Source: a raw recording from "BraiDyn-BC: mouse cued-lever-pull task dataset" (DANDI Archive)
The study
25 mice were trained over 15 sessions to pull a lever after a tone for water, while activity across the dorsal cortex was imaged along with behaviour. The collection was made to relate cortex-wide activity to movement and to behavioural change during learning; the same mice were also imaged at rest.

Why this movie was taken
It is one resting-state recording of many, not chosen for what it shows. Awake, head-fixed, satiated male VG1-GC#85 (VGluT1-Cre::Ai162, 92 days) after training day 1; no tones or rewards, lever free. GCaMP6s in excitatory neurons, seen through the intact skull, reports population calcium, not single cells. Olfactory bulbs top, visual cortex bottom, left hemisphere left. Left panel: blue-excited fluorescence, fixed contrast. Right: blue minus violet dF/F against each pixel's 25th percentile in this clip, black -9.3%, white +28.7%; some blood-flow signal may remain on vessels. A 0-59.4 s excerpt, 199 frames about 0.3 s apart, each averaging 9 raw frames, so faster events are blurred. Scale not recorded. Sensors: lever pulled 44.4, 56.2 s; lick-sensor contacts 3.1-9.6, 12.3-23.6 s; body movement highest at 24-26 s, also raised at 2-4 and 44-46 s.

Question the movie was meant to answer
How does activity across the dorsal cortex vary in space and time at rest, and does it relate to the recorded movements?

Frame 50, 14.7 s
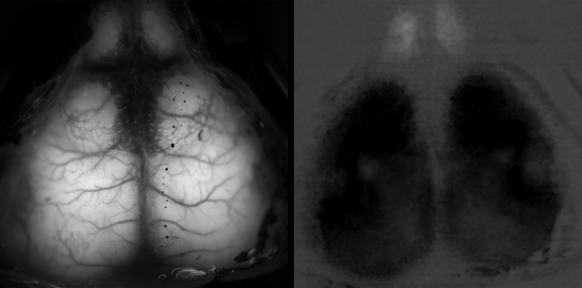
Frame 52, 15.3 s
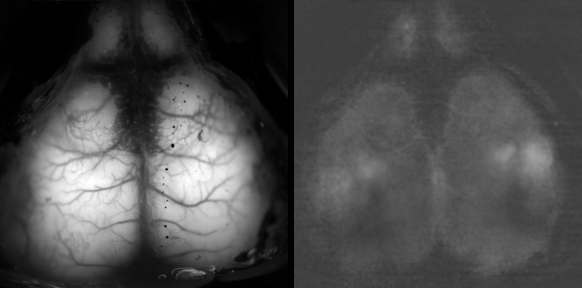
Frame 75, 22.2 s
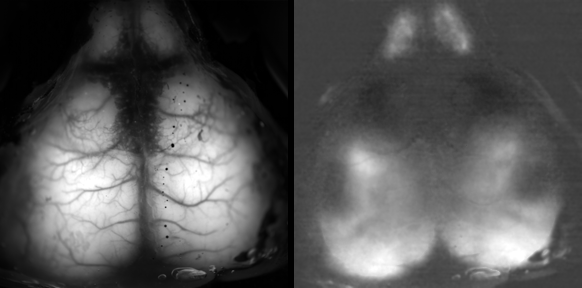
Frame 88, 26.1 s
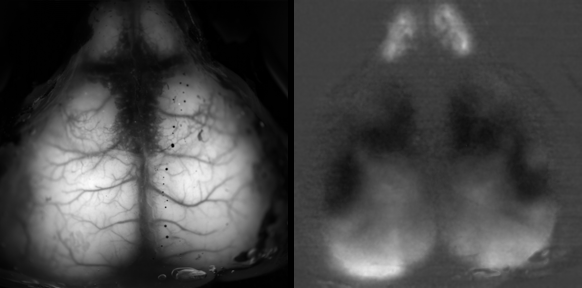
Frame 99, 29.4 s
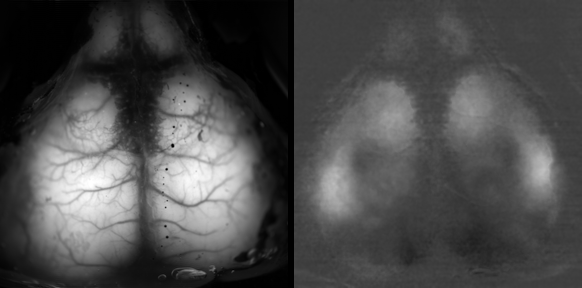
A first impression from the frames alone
A small somatosensory focus persists across cortical states during the licking period, then the same site becomes a local low after licking ends. Frames: the same compact right-sided spot stands above its surroundings at 15.3, 16.8 and 18.6 s, weakly at 20.1 s, and strongly at 21.9-22.2 s. It is also active at 9.9 s and faintly visible inside the 14.7-15.0 s shutdown, although the rest of the sheet changes state repeatedly. At 27.0 and 28.8 s, after the last lick contacts (23.6 s), the same site is one of the darkest spots. The notes conclude that no single pattern tracked licking, but they compared broad patterns, and a small orofacial or forelimb site could carry the signal. Against this, the site is also bright at 0.0 s, before the first contact, and lies in a dark region at 6.6 s, inside a licking bout. The post-lick low also overlaps the period of strong blood-flow correction after movement. Inference: tongue, jaw or forepaw feedback sustains a local module beneath the global cycle.

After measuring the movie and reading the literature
A small cortical spot brightens during licking
In one minute of rest in one mouse, a small patch of touch-related cortex, clearest on the left, stood above its surroundings during two licking bouts, but it also brightened with other movements and was not seen with the few licks that occurred without a tone or lever pull.

What could not be tested comes first: without face and paw video, an atlas or individual lick times, the body part and the cause of this signal are unknown. Several tests also went against the original, right-sided claim.

The focus itself is real: a fixed, compact spot with a left partner that is the stronger one. With the surround subtracted both sides are higher during licking (R +3.45%, L +5.01%, shift p about 0.02), and the unsubtracted lick map peaks at the same pair. But there are only two bouts. The left exceeds its neighbouring periods in 2 of 2 bouts, the right in 1 of 2; map-wide, the left passes (p 0.020) and the right does not (p 0.10). The right dips below its surround within the first bout. The supported claim is therefore a mainly left focus in one clip.

Gross movement does not explain it. With the load sensor quiet the contrast remains (map-wide p 0.025) and, on the left, exceeds that of the medial body module (p 0.020; right p 0.061). Movement without licks at 44.4-47 s raises both, so licking is not the only trigger.

Repetition is partial. In the same mouse's day-1 task movie nine lick-triggered changes average R +2.28 (6 of 9 positive) and L +1.97 (8 of 9). However, six of those licks follow tones, including the three clearest. Against tones without licks only the left differs (exact p1 0.041; right 0.21), and tone-free licks at 25.8 and 46.2 s show little. On day 10 licks are confounded with pulls. In three other mice a similar focus appears at pulls with licks; it also rises at most pulls without licks in one (n=9) and at 2 of 2 on the right in another, but not in the third (n=3). The two lick-only events show none. No lick-specific repeat is shown in the five movies opened.

Could processing make it? Nine-frame averaging blurs timing but cannot create a place. Blue alone shows the effect and image motion is negligible. The corrected panel enlarges it, because the derived violet signal is opposite in sign. The 60 s excerpt is the main risk: a slow early state could coincide with the bouts. The site was also chosen from this clip.

The post-lick low is ordinary: it recurs at 43.2 s.

Nearest opened paper is the source (PMC12307678), with lever-aligned limb and nose activity lasting past reward; forelimb and tongue-jaw sites are mapped. What remains new is small: a focus recruited by quiet licking without the body module. Aligning it to tongue, jaw and paw video across the resting sessions would decide.

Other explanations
1. Forepaw movement accompanying licking (about 45%, a version of the best explanation). For: rises with movement and with pulls lacking licks. Against: present with a quiet load sensor and no pull, though small paw movements may not register; in mouse #109, 3 pulls without licks gave falls or no rise (R 0.2, -2.2, -2.7; L -0.4, -0.8, -2.1).
2. Orofacial (tongue, jaw, lip) feedback (about 35%). For: quiet-licking contrast; in #109 the focus rises at 10 of 10 pulls with licks and at 0 of 3 without on the left. Against: lick-only events show nothing (#109 -0.6/-0.8; #119 -0.1/-0.7; n=1 each); tongue-jaw S1 is reported far lateral.
3. A slow state of the first 24 s coinciding with two bouts (about 25%). For: only two bouts, p about 0.02, right side fails three tests. Against: the left follows both bouts and drops in the gap; detrended and first-30-s maps keep the left peak, while the right peak moves to about (200,143).
4. Tone or arousal in the task movie (open). For: the clear isolated licks at 8.7, 13.1, 23.1 s all follow tones. Against: tones without licks gave L 0.1, 0.8, 0.8, -1.5, 3.3; it cannot explain the rest clip, which has no tones.
5. Gross movement as full account (low): body module shows no quiet-lick contrast.
6. Blood-flow, averaging or display artefact (<5%): see report.

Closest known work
PMC12307678 (opened in part), nearest: same dataset; lever-pull-aligned activity in upper-limb and nose S1 lasting past reward. Differs: task, not rest; not separated by licking.
PMC6859494 (opened, passages): wide-field map of tongue-jaw S1 (3.8 mm lateral, 0.0 AP) by passive stimulation, and tjM1 activity in licking. Differs: mapping under anaesthesia, no resting licks.
PMC8285666 (opened, passages): wide-field imaging of delayed licking with tjS1/tjM1 suppression and broad movement-related activity. Differs: trained task.
PMC10097678 (opened, passages): forelimb S1 position and wide-field map from passive paw movement. Differs: no spontaneous licking.
PMC7332290 (opened, passages): movement- and licking-related mesoscale GCaMP. Differs: no such focus described in what I read.
PMC10255067: search result only, not opened. PMC6768091: could not be opened.
Left as new: only the quiet-licking recruitment of one focus without the medial body module, in one clip of one mouse.

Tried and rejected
Sustained right-sided focus throughout licking: rejected (absent from bout 1 average). Post-lick low as a specific rebound: rejected, recurs at 43.2 s. Clean replication by day-1 licks: narrowed after the tone-matched test. Gross movement, image motion, clipping and violet explanations: tested, not sufficient. Lick, lever and movement regressors: too collinear. Lick-only events in other mice: n=1 each, negative. Pixel-to-millimetre conversion: abandoned, the sides gave different scales.

